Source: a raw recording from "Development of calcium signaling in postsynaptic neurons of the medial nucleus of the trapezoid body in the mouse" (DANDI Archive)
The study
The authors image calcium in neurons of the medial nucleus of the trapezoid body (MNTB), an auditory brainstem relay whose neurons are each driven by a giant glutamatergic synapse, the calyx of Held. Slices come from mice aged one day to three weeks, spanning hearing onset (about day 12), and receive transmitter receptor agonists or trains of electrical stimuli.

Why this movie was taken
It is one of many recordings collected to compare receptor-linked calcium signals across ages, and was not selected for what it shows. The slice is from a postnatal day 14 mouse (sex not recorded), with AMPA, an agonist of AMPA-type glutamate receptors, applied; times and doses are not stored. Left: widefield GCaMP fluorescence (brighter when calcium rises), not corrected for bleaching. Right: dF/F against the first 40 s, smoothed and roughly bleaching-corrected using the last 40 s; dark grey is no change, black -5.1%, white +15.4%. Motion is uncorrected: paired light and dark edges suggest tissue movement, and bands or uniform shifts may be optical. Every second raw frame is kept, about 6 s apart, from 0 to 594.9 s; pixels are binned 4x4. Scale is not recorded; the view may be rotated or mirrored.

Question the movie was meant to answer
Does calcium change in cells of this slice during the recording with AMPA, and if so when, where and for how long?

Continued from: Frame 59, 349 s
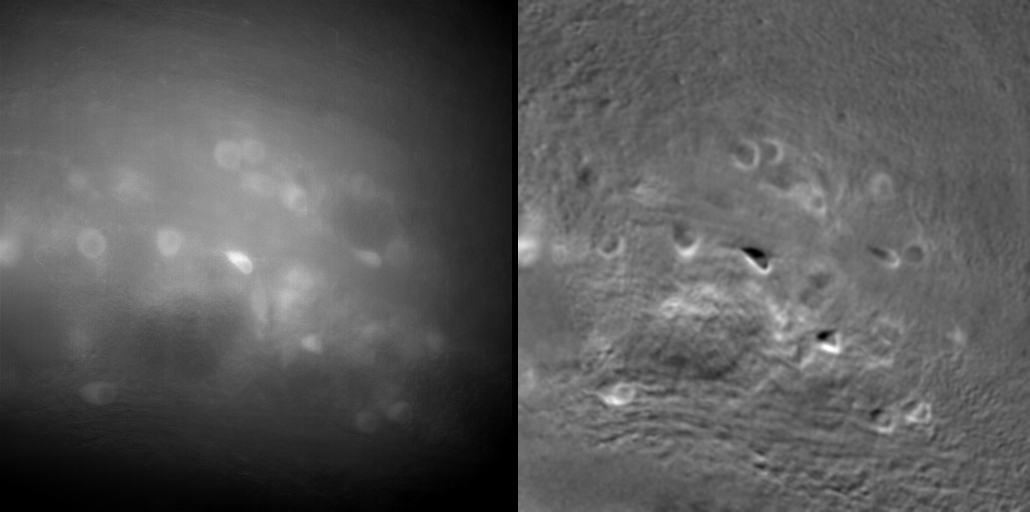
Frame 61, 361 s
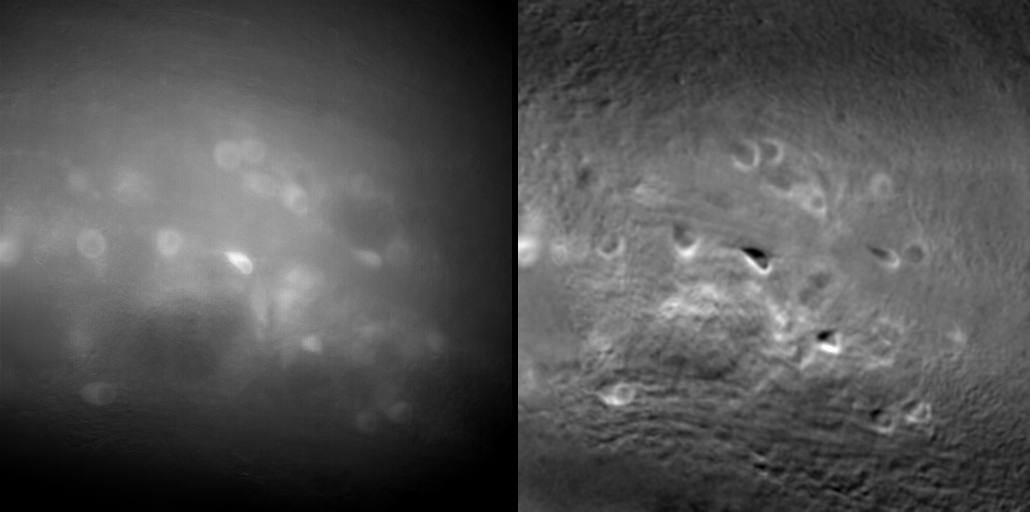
The MNTB somata hold their late-recovery state over these 12 s, with no second calcium rise and no resolvable further clearance. The close pair and triangular soma keep the same crescents, and the edge pairs of the brightest cell and compact lower soma barely change, so the tissue has also nearly stopped drifting for the moment.

The out-of-focus soma at the field edge remains raised more than three minutes after the shared rise began. With the slice this still, new movement is not needed to explain its signal from sample to sample, but an earlier focus shift could still contribute alongside slow extrusion or a small residual entry. The lower edge-side cell also keeps its uneven rim around a dimmer centre, which cannot separate lingering calcium from displacement.

The darkening of both field margins at 361 s appears within one sample and crosses cells and neuropil alike, so it is optical rather than a calcium fall.

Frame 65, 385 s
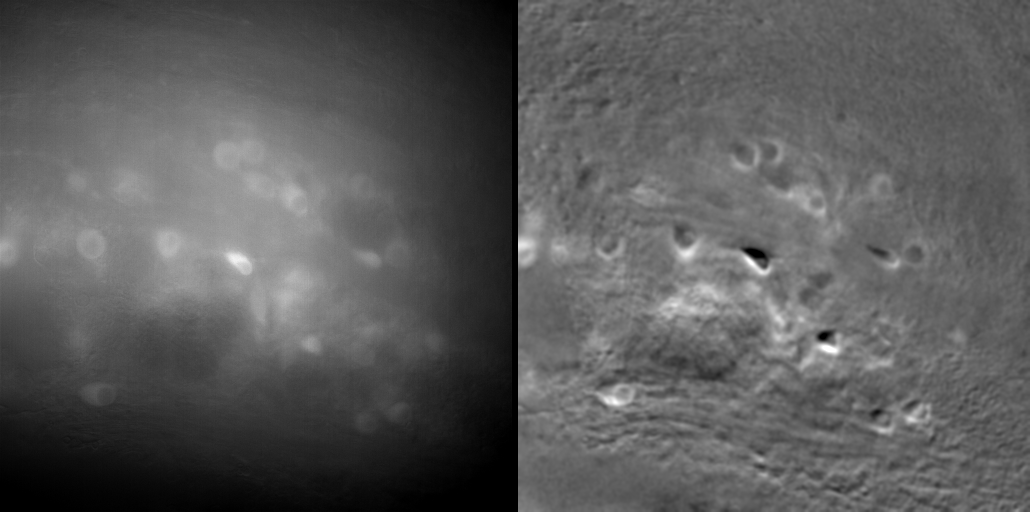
The MNTB somata stay in late recovery over these 24 s, with no second shared calcium rise. The darkened margins return to grey by 367 s while the cells keep their contrast, confirming that the change at 361 s was optical.

The out-of-focus soma at the field edge is still raised, with no resolvable fall relative to its surroundings, so any remaining clearance is very slow, or a small entry nearly balances it. The lower edge-side cell keeps the same bright lower rim, which still cannot separate lingering calcium from displacement.

The interiors of the close pair and central cluster look marginally darker by 385 s, while the slice has resumed a slow drift. The compact lower soma and the brightest cell shift by about a twentieth of a typical soma diameter, with their edge pairs keeping the same orientation. Displacement, a small focus shift or uneven bleaching is enough to explain the darker interiors, so they add little support for a calcium undershoot. If AMPA is still present, it is no longer driving a rise that this recording can resolve; desensitised receptors or washout would both fit.

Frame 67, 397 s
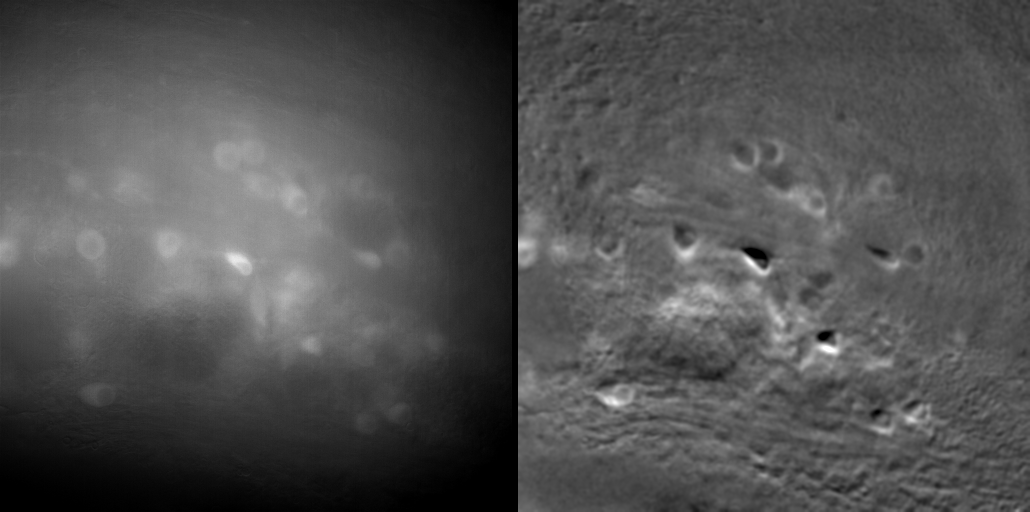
The MNTB somata stay in late recovery over these 12 s, with no second calcium rise and no resolvable clearance. The close pair, triangular soma and ring-shaped cell keep the same lower crescents, and the edge pairs of the brightest cell and compact lower soma hold their orientation, although the slice is still drifting slowly in the direction set earlier. A shift this small changes the edges too little to be obvious from sample to sample, so the stable pattern should not be taken as a motionless slice.

The soma at the field edge remains raised, with the faint patch beside it unchanged. Its signal surrounds a dimmer centre and is strong along the upper side, whereas its neighbours' crescents lie on the lower side. Shared drift alone therefore explains it poorly, which modestly favours lingering calcium, with the dim centre perhaps a nucleus lacking GCaMP. A focus change could also leave such a ring, and the field edge cuts the cell off, so this is not settled.

The field darkens by 1 to 2% over these two samples, nearly evenly across the middle and margins, cells and neuropil alike, so it is probably optical rather than a calcium fall.

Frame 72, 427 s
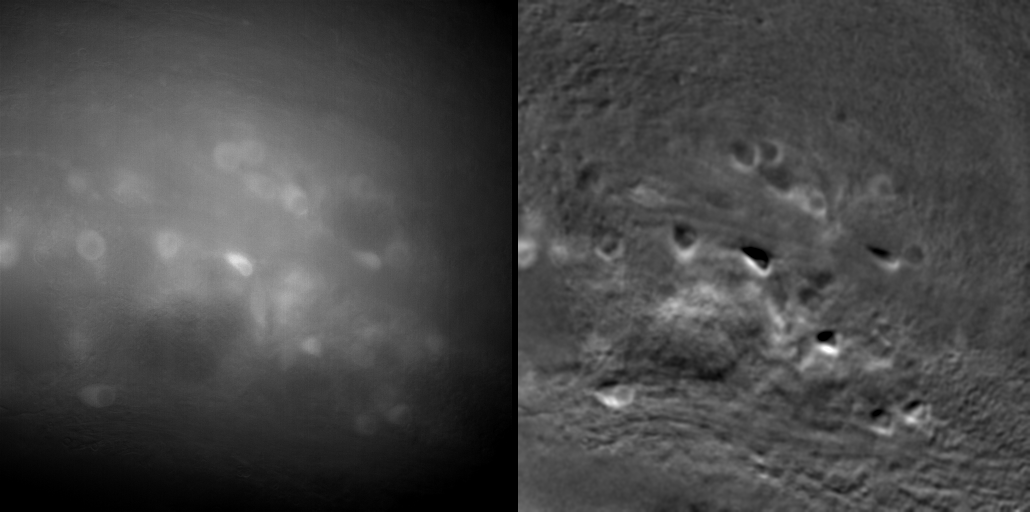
The MNTB somata stay in late recovery over these 30 s, with no second shared calcium rise and no cell clearly clearing faster. The close pair, triangular soma and ring-shaped cell keep their dark interiors and lower crescents. The edge pairs of the brightest cell and compact lower soma keep their orientation while the slice continues its slow drift.

The soma at the field edge is still raised nearly five minutes after the shared response began, and the faint patch beside it persists. It dims slightly by 427 s, but only about as much as its surroundings, so this is not evidence of clearance. A small residual entry nearly matched by extrusion would fit such a plateau, as would a fixed focus offset that leaves a constant false signal.

The field darkens by about 1% at 421 s, evenly from top to bottom and across cells and neuropil alike, so illumination or imperfect bleaching correction explains it better than a calcium fall.

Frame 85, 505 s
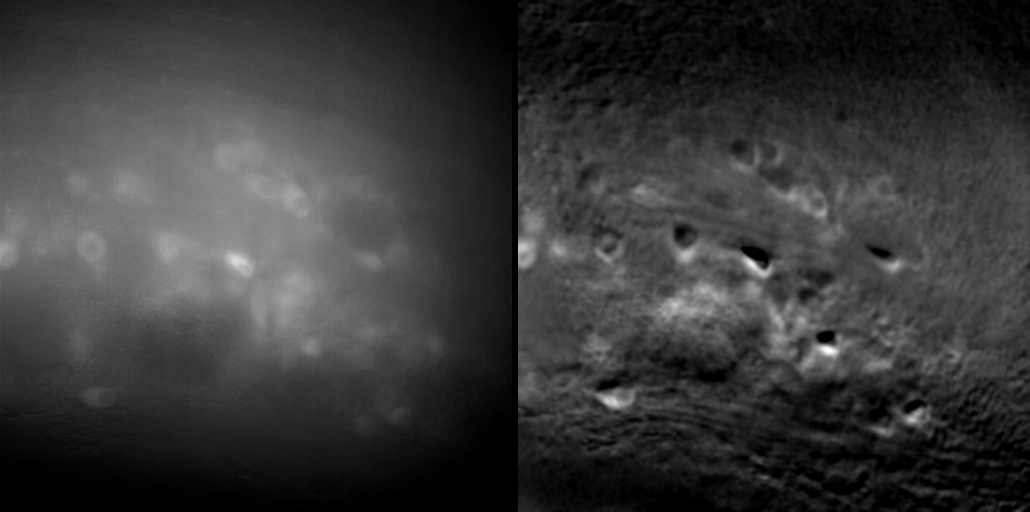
The MNTB somata stay in late recovery over these 78 s, with no second shared calcium rise. The soma at the field edge remains raised around its dimmer centre, about six minutes after the shared response began. It shows no resolvable clearance and even gains slightly on its surroundings. Slow extrusion alone would be expected to lower such a signal by now, so a small continuing entry or a fixed focus offset fits better; the slight gain could come from refocusing. The bleaching correction relies on the last 40 s, which limits what can be said about so slow a tail.

The round cell beside the smaller elongated one gradually loses its dark interior, nearly matching its surroundings by 493 s. Calcium could be recovering from an undershoot, but the elongated cell's dark edge grows over the same period and the close pair's interiors shift slightly, so continued slow drift or refocusing is more likely.

The strong darkening of both margins at 499 and 505 s begins within one sample, spares the middle of the field and crosses cells and neuropil alike, so it is optical.

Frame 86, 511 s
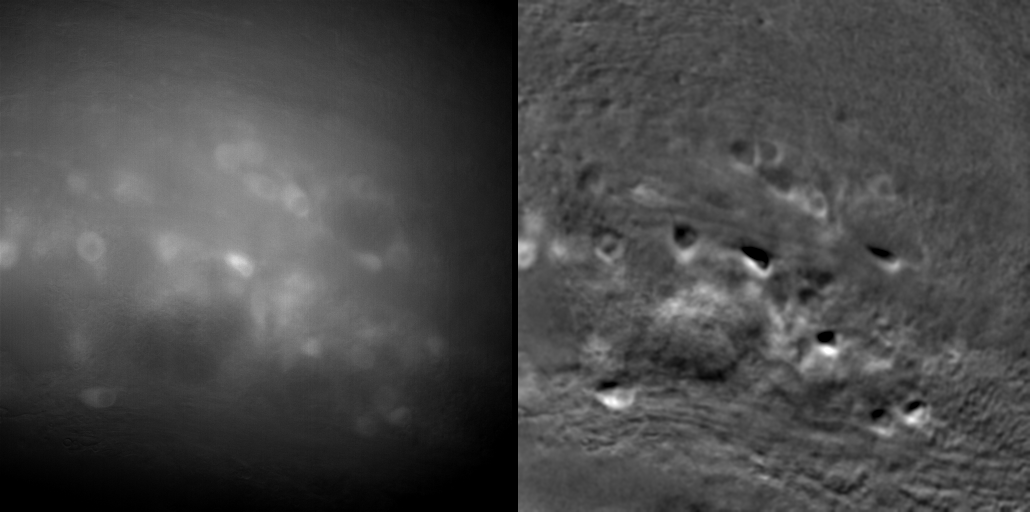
The MNTB somata stay in late recovery, with no new calcium rise or fall in these 6 s. The dark margins of 505 s return to grey while the cells keep their contrast, which confirms that the darkening was optical and that calcium did not drop in the cells there.

With the margins restored, the lower edge-side cell shows a dark upper edge above a bright lower body, in the same orientation as the edge pairs of the brightest cell, the compact lower soma and the two small somata at the lower margin. Such a shared direction fits slice displacement better than prolonged calcium in that one cell, though a small residue cannot be excluded.

The soma at the field edge is still raised around its dimmer centre and does not change with the margins, so its signal does not follow the field-wide flicker. Small continuing calcium entry or a fixed focus offset both remain possible.

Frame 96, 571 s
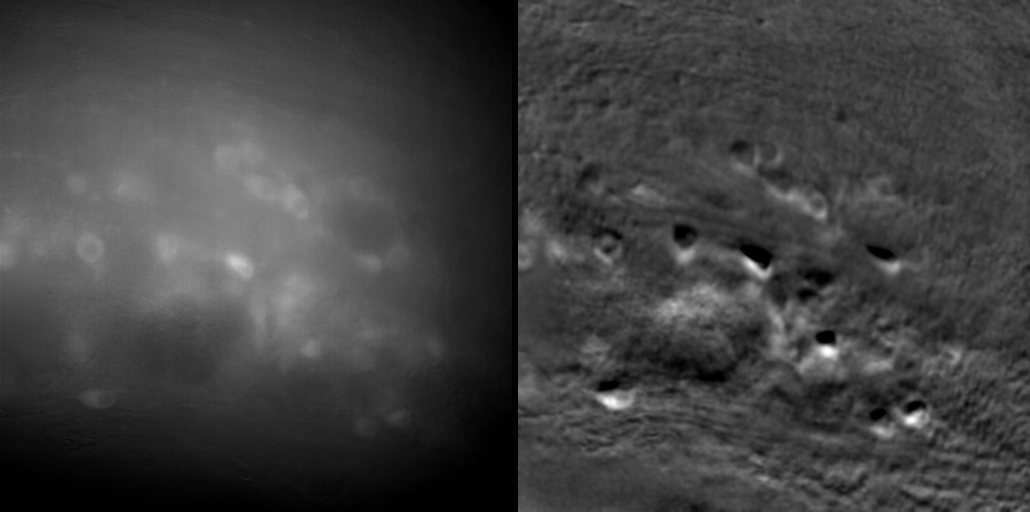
The soma at the field edge finally loses much of its signal, while the other MNTB somata stay in late recovery with no second shared rise. Its bright ring is still clear at 541 s, weakens by 553 to 559 s and is faint by 571 s, when its excess over its surroundings has fallen from about 4% to 2%. The cell also dims in the uncorrected fluorescence, and the ring-shaped neuron beside it hardly changes, so field-wide flicker alone is a poor explanation.

This weakens the fixed focus offset I kept open at 505 and 511 s, because a constant offset should not fade. The cell was probably sustaining a small calcium entry that has now stopped or been overtaken by extrusion, about seven minutes after the shared rise began. A fresh focus shift remains possible: a soma near the upper edge of the group loses its ring shape over the same interval. The central cluster looks darker, but only as much as the field around it. The other edge pairs keep their orientation as the slow drift continues.

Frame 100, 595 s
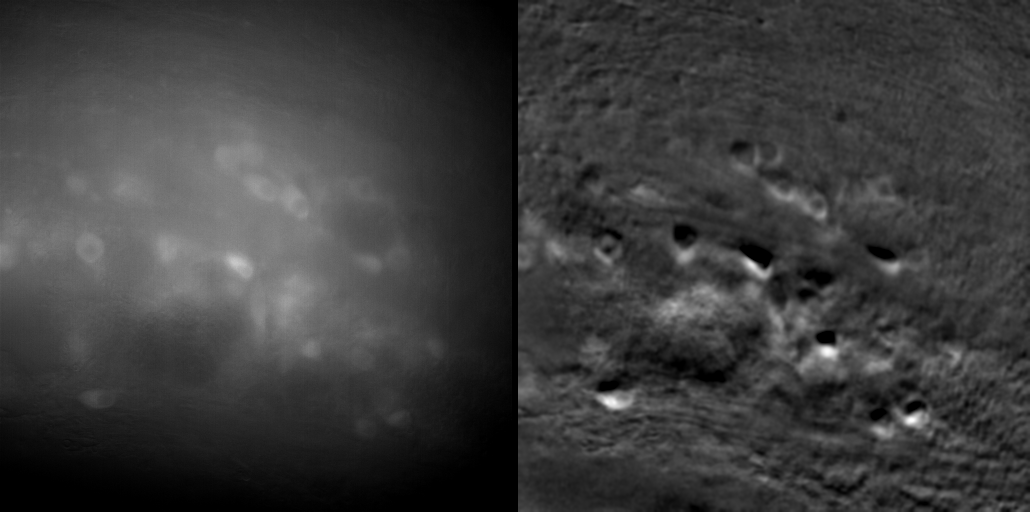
The MNTB somata end the recording in late recovery, with no second calcium rise over these 24 s. The soma at the field edge stays faint and does not rebound, so its fade by 571 s was more than a momentary flicker. Renewed extrusion dominance or the end of a small entry still fits, but a lasting focus shift cannot be excluded. The close pair, ring-shaped cell and lower edge-side cell keep their crescents while the slow drift continues. The triangular and ring-shaped somata are still clearly larger than at the start, though blur now limits exact sizes. Both margins darken at 577 s and recover by 583 s across cells and neuropil alike, which is optical.

Taken together, the movie shows one shared calcium rise, beginning around 144 s and mostly reversed within about a minute in most sharp somata, a slower diffuse signal among them, swelling that begins near the peak and does not clearly reverse, and one doubtful, longer tail. AMPA is the probable cause, and desensitisation, channel inactivation or washout could each have ended the response. Because the bleaching correction uses these last 40 s, it cannot establish that resting calcium fully returned to its starting level.

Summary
MNTB principal neurons are normally driven by glutamate from one calyx of Held. Bath AMPA bypasses the calyx, so calcium can enter through AMPA receptors, which at this synapse contain little GluA2 and are calcium-permeable (PMC6961283), or through voltage-gated channels opened by depolarisation. Buffers, pumps and exchangers then restore it.

The somata were quiet at first, and from about 42 s slow tissue drift gave cells paired dark and light edges. The first somata brightened at 144 s, and by 150 s about a dozen had risen across their whole bodies. Blurred, probably deeper cells joined by 156 to 162 s. Early responders began fading at about 168 s, and by 192 to 216 s most of the somatic rise had reversed, perhaps through receptor desensitisation, channel inactivation or AMPA washout. A diffuse signal among the cells peaked later, at 174 to 180 s, and fell over minutes. As calcium peaked, many somata began to swell, and they stayed enlarged. No second shared rise followed. One out-of-focus soma at the field edge stayed raised until about 541 s and was faint by 571 s. Later dark interiors and crescents mostly reflect swelling, drift or refocusing, so they are weak evidence for a calcium undershoot.

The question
The movie answers this partly. Calcium very probably rose once in many scattered somata, starting at about 144 s and standing 2 to 4% above their surroundings at the peak, for about a minute in most. The 162 s frame shows whole-soma signals in the close pair, triangular soma, central cluster and several lower cells; by 246 s most are reduced to rims or crescents. Haze was concentrated around the responding cells and was still about half its peak at 246 s, so deeper cells or dendrites probably recovered more slowly. The brightest cell rose less than this haze and showed no clear response. The field-edge soma is still raised at 397 s and faint at 595 s, but defocus leaves its time course uncertain. AMPA is the probable cause: two other AMPA recordings at this age also brighten from about the same time, though no application time or antagonist control confirms it. Drift, field-wide flicker and a correction based on the last 40 s prevent reliable late amplitudes or proof of full recovery.

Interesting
1. Many somata swelled. In the close pair, triangular, ring-shaped and round cells, radius was stable until about 170 s, was about 8 to 10% larger by 192 s and 11 to 24% larger by 246 s, and calcium fell while volume grew. AMPA-driven ion and water entry could do this; NMDA and domoic acid swell neurons in other slices (PMC8536653). Confidence is moderate, because edges stayed sharp at first but focus drifted later. Measure soma volume in z-stacks with a volume marker, with and without lowered external chloride or an AMPA receptor blocker.

2. The field-edge soma kept its signal for about seven minutes. It may have sustained a small calcium entry or cleared calcium slowly. Confidence is low to moderate, because focus changed and the field cut the cell off. Centre it, track focus with a calcium-insensitive marker, and wash in an AMPA receptor blocker during the tail.

3. The brightest elongated cell showed no clear rise, while the smaller one brightened faintly from 36 to 60 s and again from about 96 s, before the shared response. They could be damaged, saturated with calcium or a different cell type; the early rises could be spontaneous. Confidence is low, because drift affects both. Identify them by staining or patch recording, and repeat with vehicle and motion correction.

